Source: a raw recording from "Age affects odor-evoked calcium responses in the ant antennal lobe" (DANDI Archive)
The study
The authors image the antennal lobe of living clonal raider ants (Ooceraea biroi) while giving five general odorants, two alarm pheromones or paraffin oil solvent, at 3% or 48%. Ants are about two weeks old (nurse-like) or two months old (forager-like), to test whether odour coding differs with age.

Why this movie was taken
It is one trial of many, from a 61-day-old worker given 3% 4-methyl-3-heptanone (alarm pheromone), triggered from 2.4 to 7.4 s. The same ant has another trial with this odour. GCaMP6s reports calcium in Orco-positive olfactory sensory axons in the glomeruli. Two-photon imaging, right lobe; up is lateral, right anterior. Top row: mean of 4 planes 25-70 µm deep; bottom row: mean of 4 planes 85-130 µm deep. Left: fluorescence. Right: dF/F against the first 3 volumes (dark grey no change, brighter a rise, black a fall). 40 volumes, 1.21 s apart, 0 to 47.18 s; pixels 0.385 µm. Only 8 of 33 planes are used, so other glomeruli are missed. Images are aligned in x and y only: depth shifts can cause flicker or mottling, and bleaching is uncorrected.

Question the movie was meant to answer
Does calcium in the lobe change around the odour period, and if so where, when and for how long?

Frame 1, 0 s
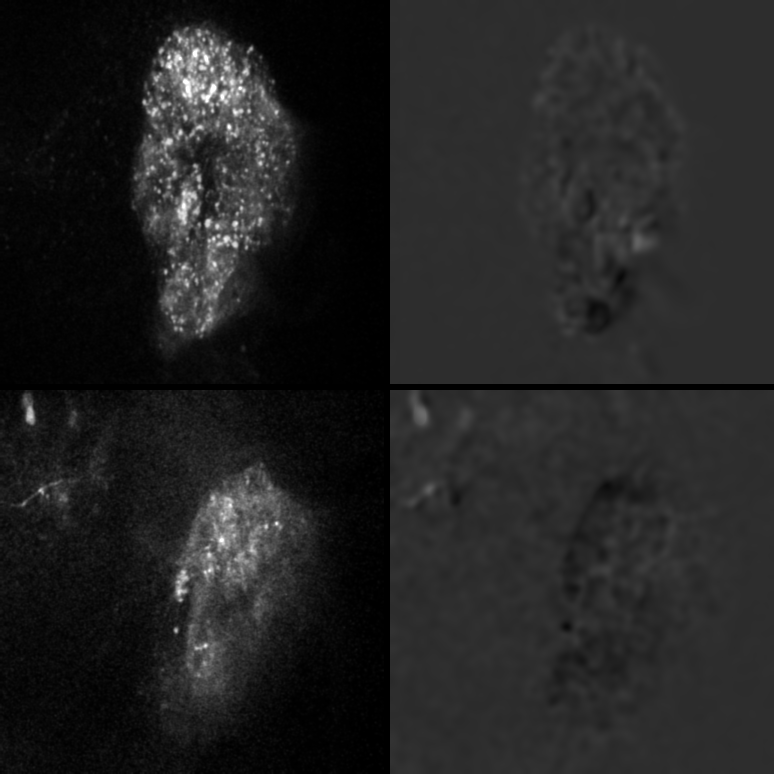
The right antennal lobe of this forager-aged worker is at rest, awaiting the odour. Olfactory sensory neurons in the antenna use a tuned odorant receptor together with the co-receptor Orco, and their axons end here in glomeruli, where they contact projection neurons and local interneurons. In insects generally, axons carrying the same receptor converge on the same glomerulus, so an odour is represented by which glomeruli become active. When spikes reach the terminals, calcium enters and drives transmitter release; GCaMP6s reports that presynaptic calcium, with a decay slow enough to outlast the spikes. Earlier work in this species found that alarm pheromones activate only a few glomeruli, so a small, local rise is plausible when 4-methyl-3-heptanone arrives at 2.4 s.

GCaMP6s-filled terminals pack the superficial lobe as dense puncta around a dimmer core, and are fainter in the deeper planes. This resting brightness reflects indicator amount as well as calcium. The dF/F is nearly flat: a small anterior-medial patch is slightly high and the medial end slightly low, while a thin process and a compact bright structure posterior-lateral to the deep lobe are also raised. All precede the odour and lie within the baseline itself, so they probably reflect spontaneous activity or depth shifts.

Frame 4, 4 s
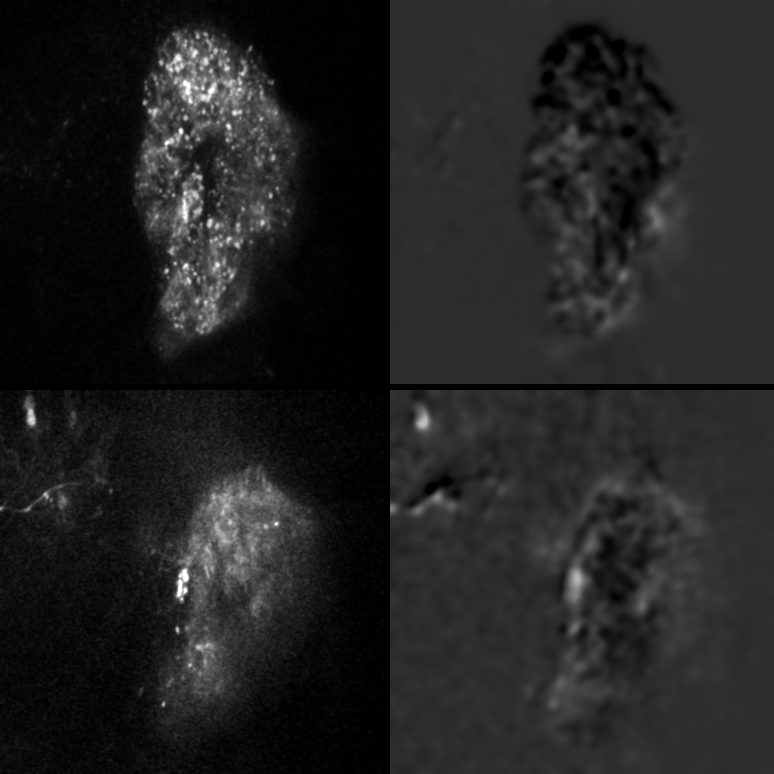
About a second after the odour trigger, the brain itself appears to have shifted, and that movement makes any calcium response hard to read. The thin process posterior to the lobe now gives a paired fall and rise along its length, as expected if it moved sideways. Many deep-lobe puncta lose definition while the lobe edges brighten, so different tissue has probably entered the sampled depths. The broad dF/F fall across the lateral superficial lobe fits this too, and need not mean that sensory axons were silenced. The ant may have moved in response to the alarm pheromone, but handling or airflow could do the same.

Three local rises could include presynaptic calcium: a punctate cluster on the posterior margin of the deep lobe, a patch on the anterior superficial margin, near the spot already raised before odour, and a fainter crescent, about 15% above baseline, on the anterior side of the deep lobe. Signal stayed nearly flat until just before the trigger, so the timing fits a response, but one volume cannot separate it from displacement. A glomerular rise that stays in place while the tissue around it changes would be stronger evidence.

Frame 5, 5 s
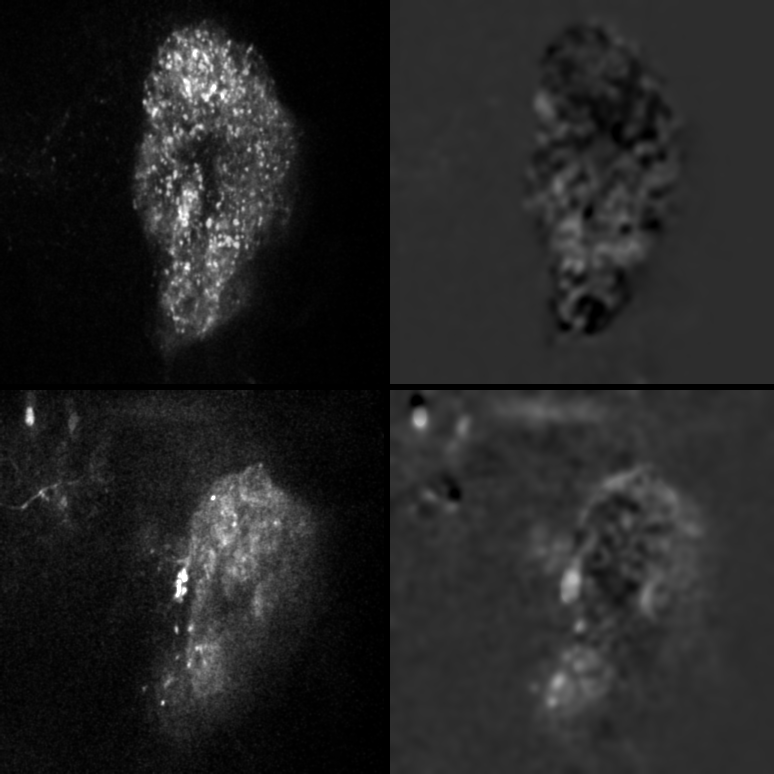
Two confined groups of sensory terminals are brightening about 2.5 s into the odour pulse, probably from odour-driven presynaptic calcium, although the brain is still moving around them. The crescent on the anterior side of the deep lobe has grown from about 15% to 26% above baseline and shows as a brighter patch in the fluorescence. A small patch on the posterior side of the superficial lobe, below baseline at 4 s, is now nearly 20% up. In this ant's other trial with the same odour, the same two places brighten at the same time as round patches in stiller tissue; neither shows a sustained rise when the ant is given ethylpyrazine. Depth shifts still make the sizes of these rises unreliable.

Most other changes fit displacement. At the medial end of the lobe the superficial terminals switch from slightly raised to strongly reduced while a deeper patch rises, the deep lobe's rim brightens around a darker core, and the compact structure posterior-lateral to the lobe pairs a fall with a rise. The anterior superficial patch has vanished within one volume; since the deep crescent was already present alongside it at 4 s, they are probably different tissue. The posterior-margin cluster remains raised, but such bright puncta are sensitive to refocusing.

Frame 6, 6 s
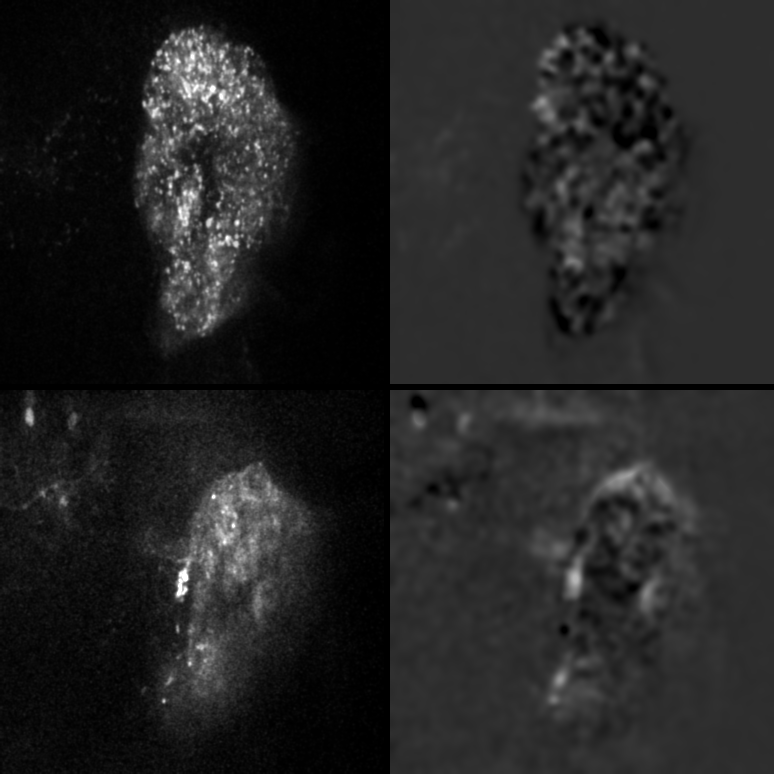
Both candidate glomerular regions hold their rises about 3.6 s into the odour pulse while displacement elsewhere changes, which supports presynaptic calcium in them. The anterior crescent of the deep lobe stays about 27% above baseline, and the posterior superficial patch climbs to about 30%. The darkened core and bright lateral rim beside the crescent show that tissue is still out of place, so part of either rise could be refocusing. Their match to the places that brighten in this ant's other trial with the odour makes refocusing alone unlikely.

Some of the earlier displacement seems to be reversing. The broad rise at the medial end of the deep lobe has largely collapsed within one volume, leaving a few puncta on its posterior edge, and the medial fall and band in the superficial lobe have weakened too. Loss of a calcium signal in mid-pulse would be unexpected, so tissue leaving the sampled depths is the likelier cause. The posterior-margin cluster stays raised for a third volume, but a punctum just medial to it has flipped from rise to fall, so motion still affects that margin.

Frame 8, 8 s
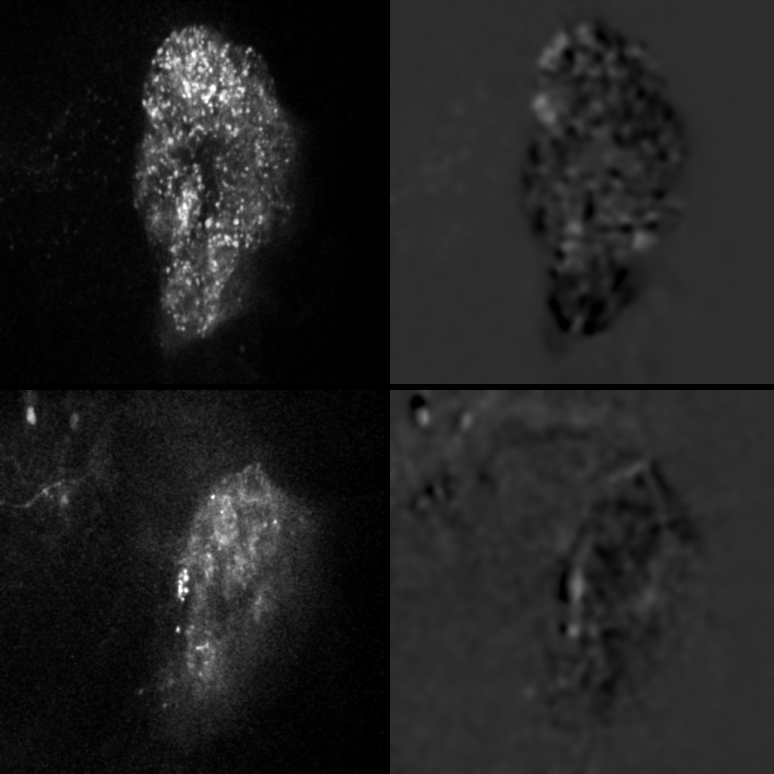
The brain has largely returned to its starting depth about a second after the odour trigger ended, and both candidate glomerular responses dip with it. The deep lobe's lateral rim, already weaker at 7 s, is almost gone, and the medial puncta vanish within one volume, along with a band of signal outside the lobe. Sensory terminals could lose calcium at odour offset, but their GCaMP6s signal would not explain the loss outside the lobe, so motion reversing fits better. The posterior-margin cluster now pairs a fall with a rise, so its earlier persistent brightening was probably displacement, not presynaptic calcium.

The anterior crescent held near 28% until the pulse ended and has now faded to a trace. The timing suits odour offset, but refocusing could equally explain so abrupt a loss, and could have enlarged the rise before it. The posterior superficial patch reached about 43% late in the pulse, its highest so far, and remains raised at about 24% through the settling, as slowly clearing calcium would. Elsewhere the superficial lobe again has a slightly high anterior-medial spot and a low medial end, much as before odour, arguing against an odour origin for those features.

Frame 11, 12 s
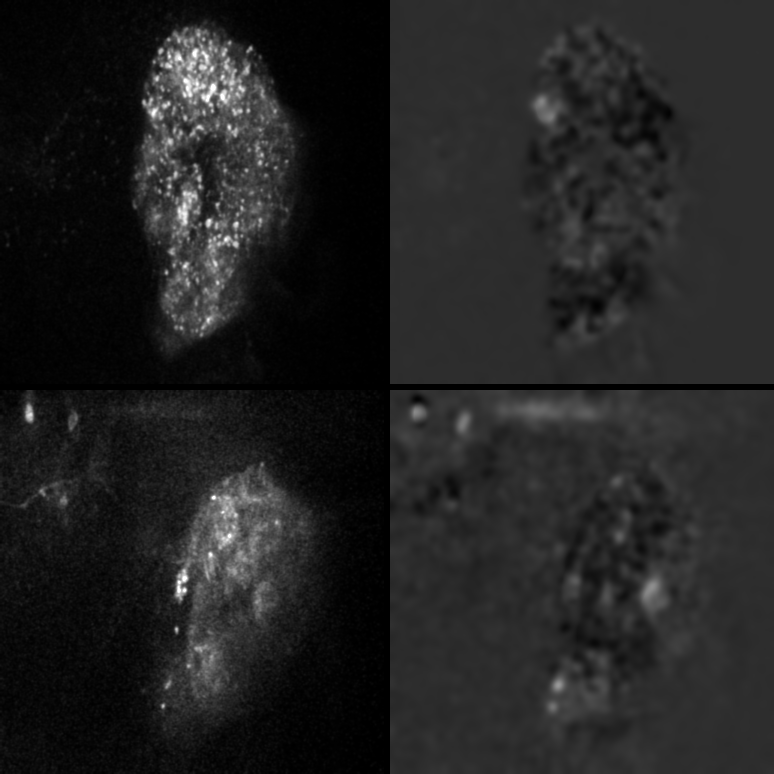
Both responding regions of sensory terminals remain active after the odour trigger ended. On the anterior side of the deep lobe, the trace left at 8 s recovers over three volumes to about 35% above baseline, a compact, rounded rise slightly larger than the one held during the pulse and also visible as a brighter patch in the fluorescence. It has no matching fall beside it, unlike the displaced puncta. The posterior superficial patch holds its position at about 25-35% while the mottling around it changes, down from its peak near 7 s.

Lingering odour, prolonged receptor firing or slow clearance could sustain calcium after the pulse. In the antennal-lobe projection neurons of another ant, many odour responses return to baseline over several seconds, and some peak after the odour ends (PMC2841603). In this ant's other trial with the odour, both regions also stay raised until about 11 s. The dip and recovery in the deep region are probably refocusing laid over that signal, since a band outside the lobe brightens alongside. The medial deep-lobe rise is less secure, being led by bright marginal puncta with a diffuse patch appearing later.

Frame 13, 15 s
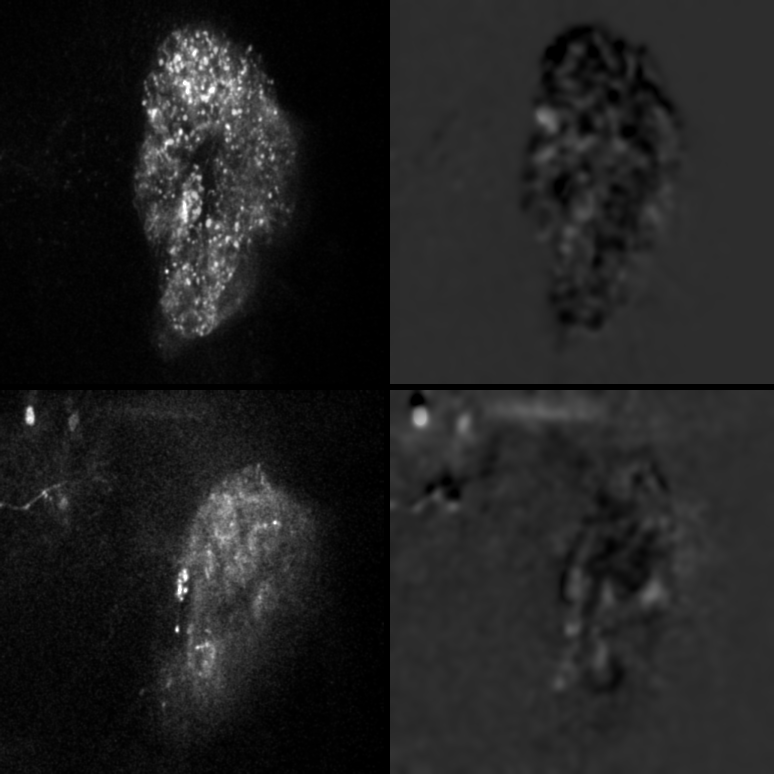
The anterior glomerular region of the deep lobe still carries a rise 7 s after the odour trigger ended, consistent with lingering presynaptic calcium. At 13 s the band outside the lobe vanishes while this compact rise stays in place at about 28%; at 15 s the band returns but the rise fades further, to about 19%. If refocusing alone drove both, they should have changed together. The posterior superficial patch holds at about 33% at 13 s, then loses most of its lateral part at 15 s while its medial part stays bright.

The deep region's fading could be calcium clearing from the terminals, but the brain shifts again at 15 s: the compact structure and thin process posterior to the lobe pair falls with rises, and the lateral superficial terminals and deep core darken. Neither the decay rate nor the partial loss of the superficial patch can therefore be read as calcium clearance. The diffuse medial deep rise is lost within one volume, leaving marginal puncta that keep changing, so it was probably displacement.

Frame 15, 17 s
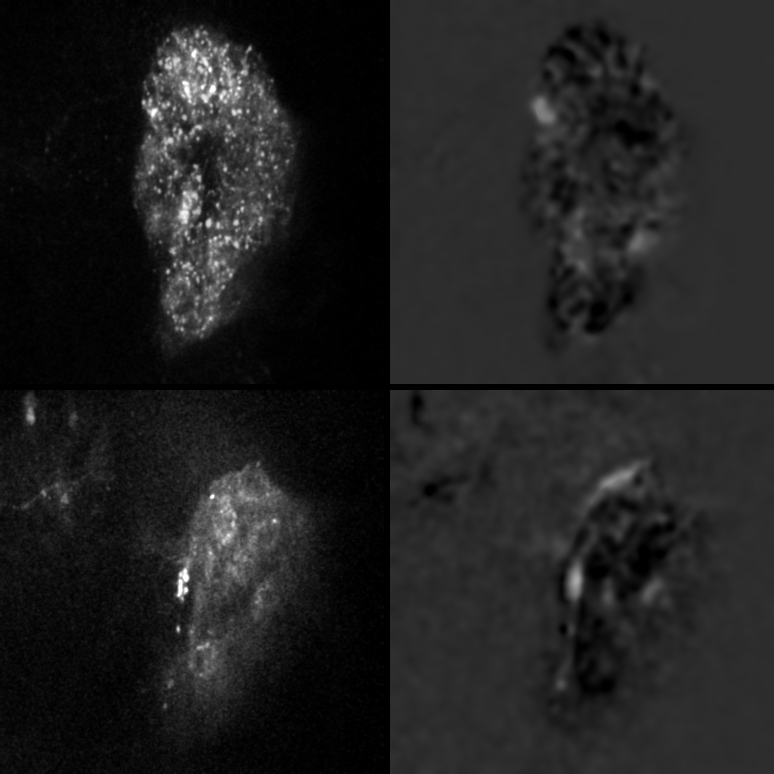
The brain has moved again about 10 s after the odour trigger ended, and tissue displacement dominates this interval. The deep lobe's lateral and posterior rim brightens by 16 s and becomes a thin, nearly continuous edge at 17 s around a darkened core. Meanwhile the compact structure posterior to the lobe loses its paired rise, leaving only a fall, and the band outside the lobe disappears. Such coordinated changes in and beyond the glomeruli fit tissue crossing the sampled depths, not widespread inhibition of sensory axons.

The anterior deep rise outlasts the band again, which keeps lingering presynaptic calcium possible, but it narrows and then becomes a dim oblique streak, so motion is now reshaping it. The posterior superficial patch has rebrightened and moved slightly laterally; its weakening at 15 s was therefore not simple calcium clearance. An anterior-medial superficial patch appears only at 17 s, and its late onset amid this shift makes displacement likelier than an odour response.

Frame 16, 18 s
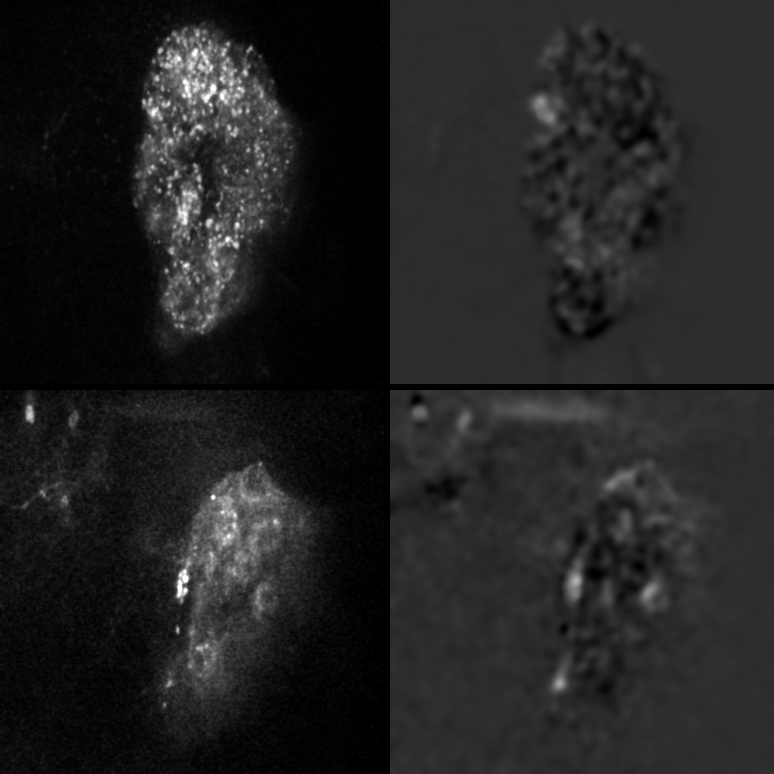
The brain is swinging partly back, so displacement still sets most of the pattern about 11 s after the odour trigger ended. Within one volume the deep lobe's long posterior-lateral rim breaks up and its dark core becomes less uniform. The compact structure posterior to the lobe regains its paired rise and the band outside the lobe reappears. The anterior-medial superficial patch is already gone and slightly below baseline, which supports displacement there.

The anterior deep rise recovers from a dim streak to about 29%, close to its level at 13 s, as a compact, hook-shaped patch, and the fluorescence there shows a partial ring of terminals, probably the edge of one glomerulus. Its rebound alongside the band shows that refocusing changes how much of this glomerulus is in view. Calcium lingering from the odour could supply the signal that is revealed, but a rebound this late is not a fresh odour response. The posterior superficial patch persists at about 33%, again with little change while the deeper tissue moves.

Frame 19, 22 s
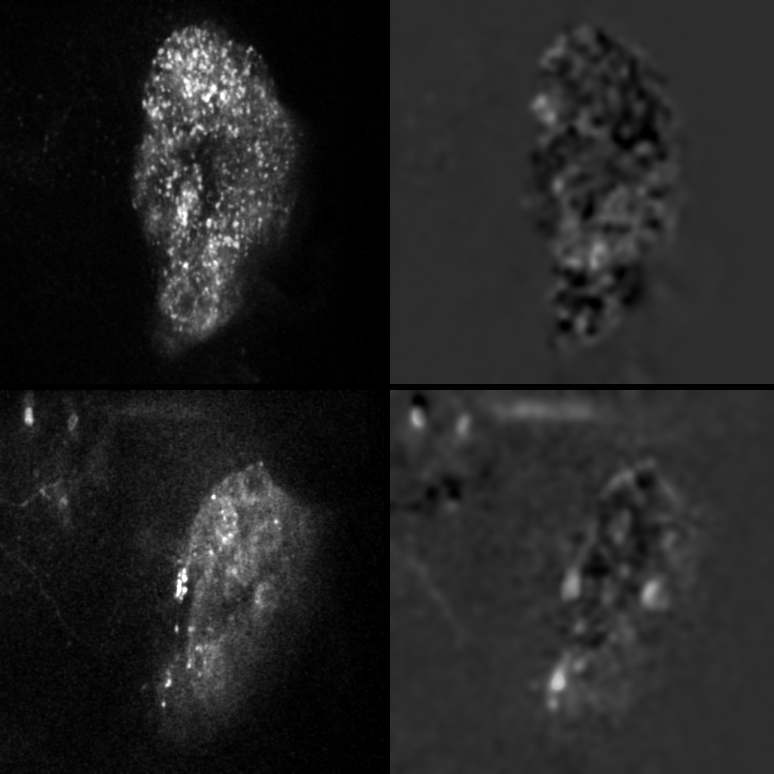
The brain has mostly stopped swinging and seems to be settling at a new depth rather than returning to its starting position, about 15 s after the odour trigger ended. The band outside the lobe and the edges of the deep lobe barely change, while a fine process posterior to the lobe gradually enters the sampled planes, becoming clear by 22 s. That process was not sampled at baseline, so positive dF/F can simply mean different tissue is in view.

The anterior deep rise persists and fills from a hook into a brighter, compact patch, reaching about 43%, more than during the odour. Clearing calcium would not make it strengthen this late, so better focus on this glomerulus probably accounts for the increase, although continued sensory firing remains possible. At the medial end of the deep lobe, a diffuse rise appears at 21 s and largely fades by 22 s, leaving bright marginal puncta, as brief refocusing would. The posterior superficial patch dims slightly but holds its place; calcium clearance and displacement could both contribute.

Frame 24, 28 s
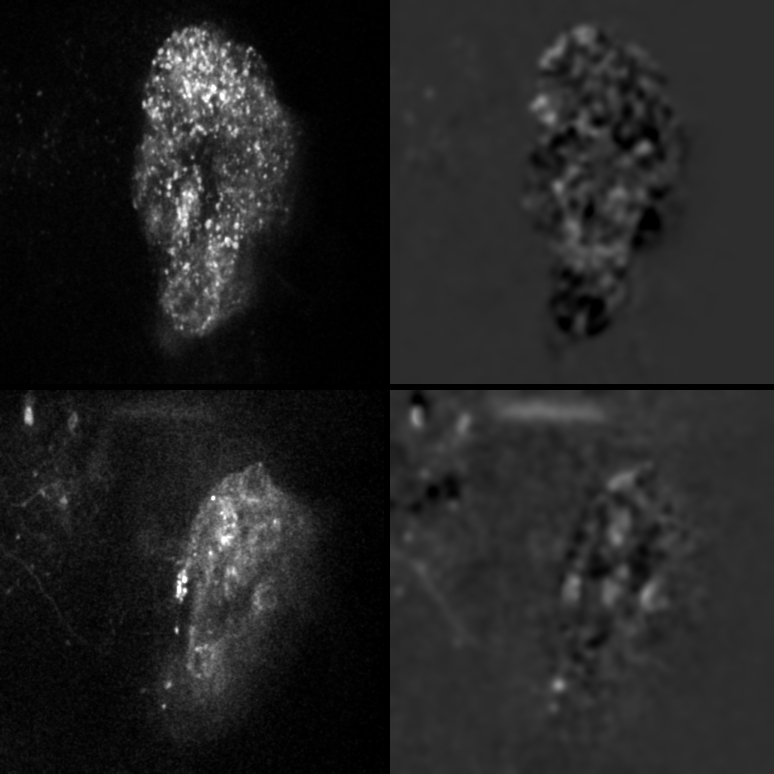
The brain is holding near its new depth about 20 s after the odour trigger ended, with only small residual shifts, so no new odour response is evident. The band outside the lobe and the structures posterior to it barely change, but the deep lobe still flickers. Its anterior rise and the medial marginal puncta both weaken by 25 s, rebound at 27 s and weaken again by 28 s. Rising and falling together, between a glomerulus and puncta at the lobe's far margin, points to shared motion, so the size of the anterior rise no longer tracks calcium at this stage.

Rims of terminals remain visible there and stand out more at the medial end, as expected when different glomerular sections are sampled. Faint central and lateral deep patches strengthen gradually, but so late that refocusing is likelier than odour. The superficial medial end stays darker from 23 s, probably from depth or bleaching; lower calcium cannot be excluded. The posterior superficial patch stays near 30%, without clear decay towards baseline.

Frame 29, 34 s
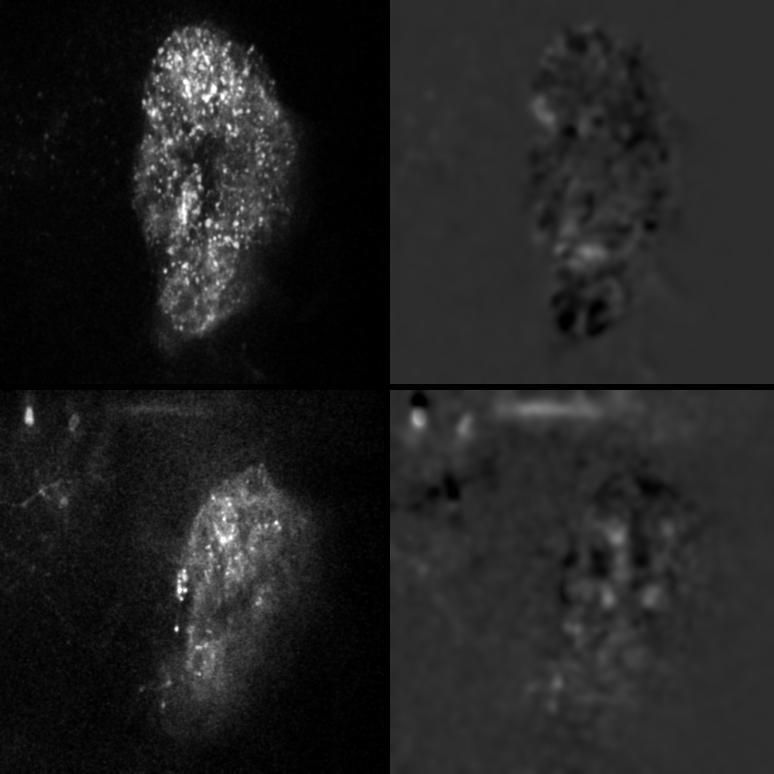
The brain is drifting again, apparently partway back towards its starting depth, and both odour-responsive regions fade as it does, about 27 s after the trigger ended. The superficial mottling flattens over several volumes and the fine process posterior to the lobe fades from the sampled planes by 34 s. The return is uneven: the deep lobe's posterior-margin cluster and lateral tip switch from rise to weak fall, while the band outside the lobe remains. A brief jolt at 29 s nearly erases the compact structure's paired signal and weakens the band while brightening the medial puncta; all largely reverse by 30 s.

The anterior deep rise survives this jolt, so it does not simply follow the band, but it dims to 10-15% by 33-34 s as its ring of terminals blurs. The posterior superficial patch halves, from about 27% at 29 s to 15% at 34 s, mainly in its lateral part. Refocusing and calcium clearance could both contribute, and what remains once the lobe again resembles its starting view is only a small residue. Persistent darkening at the superficial medial end, despite the flattening elsewhere, could reflect local displacement, bleaching or lower calcium.

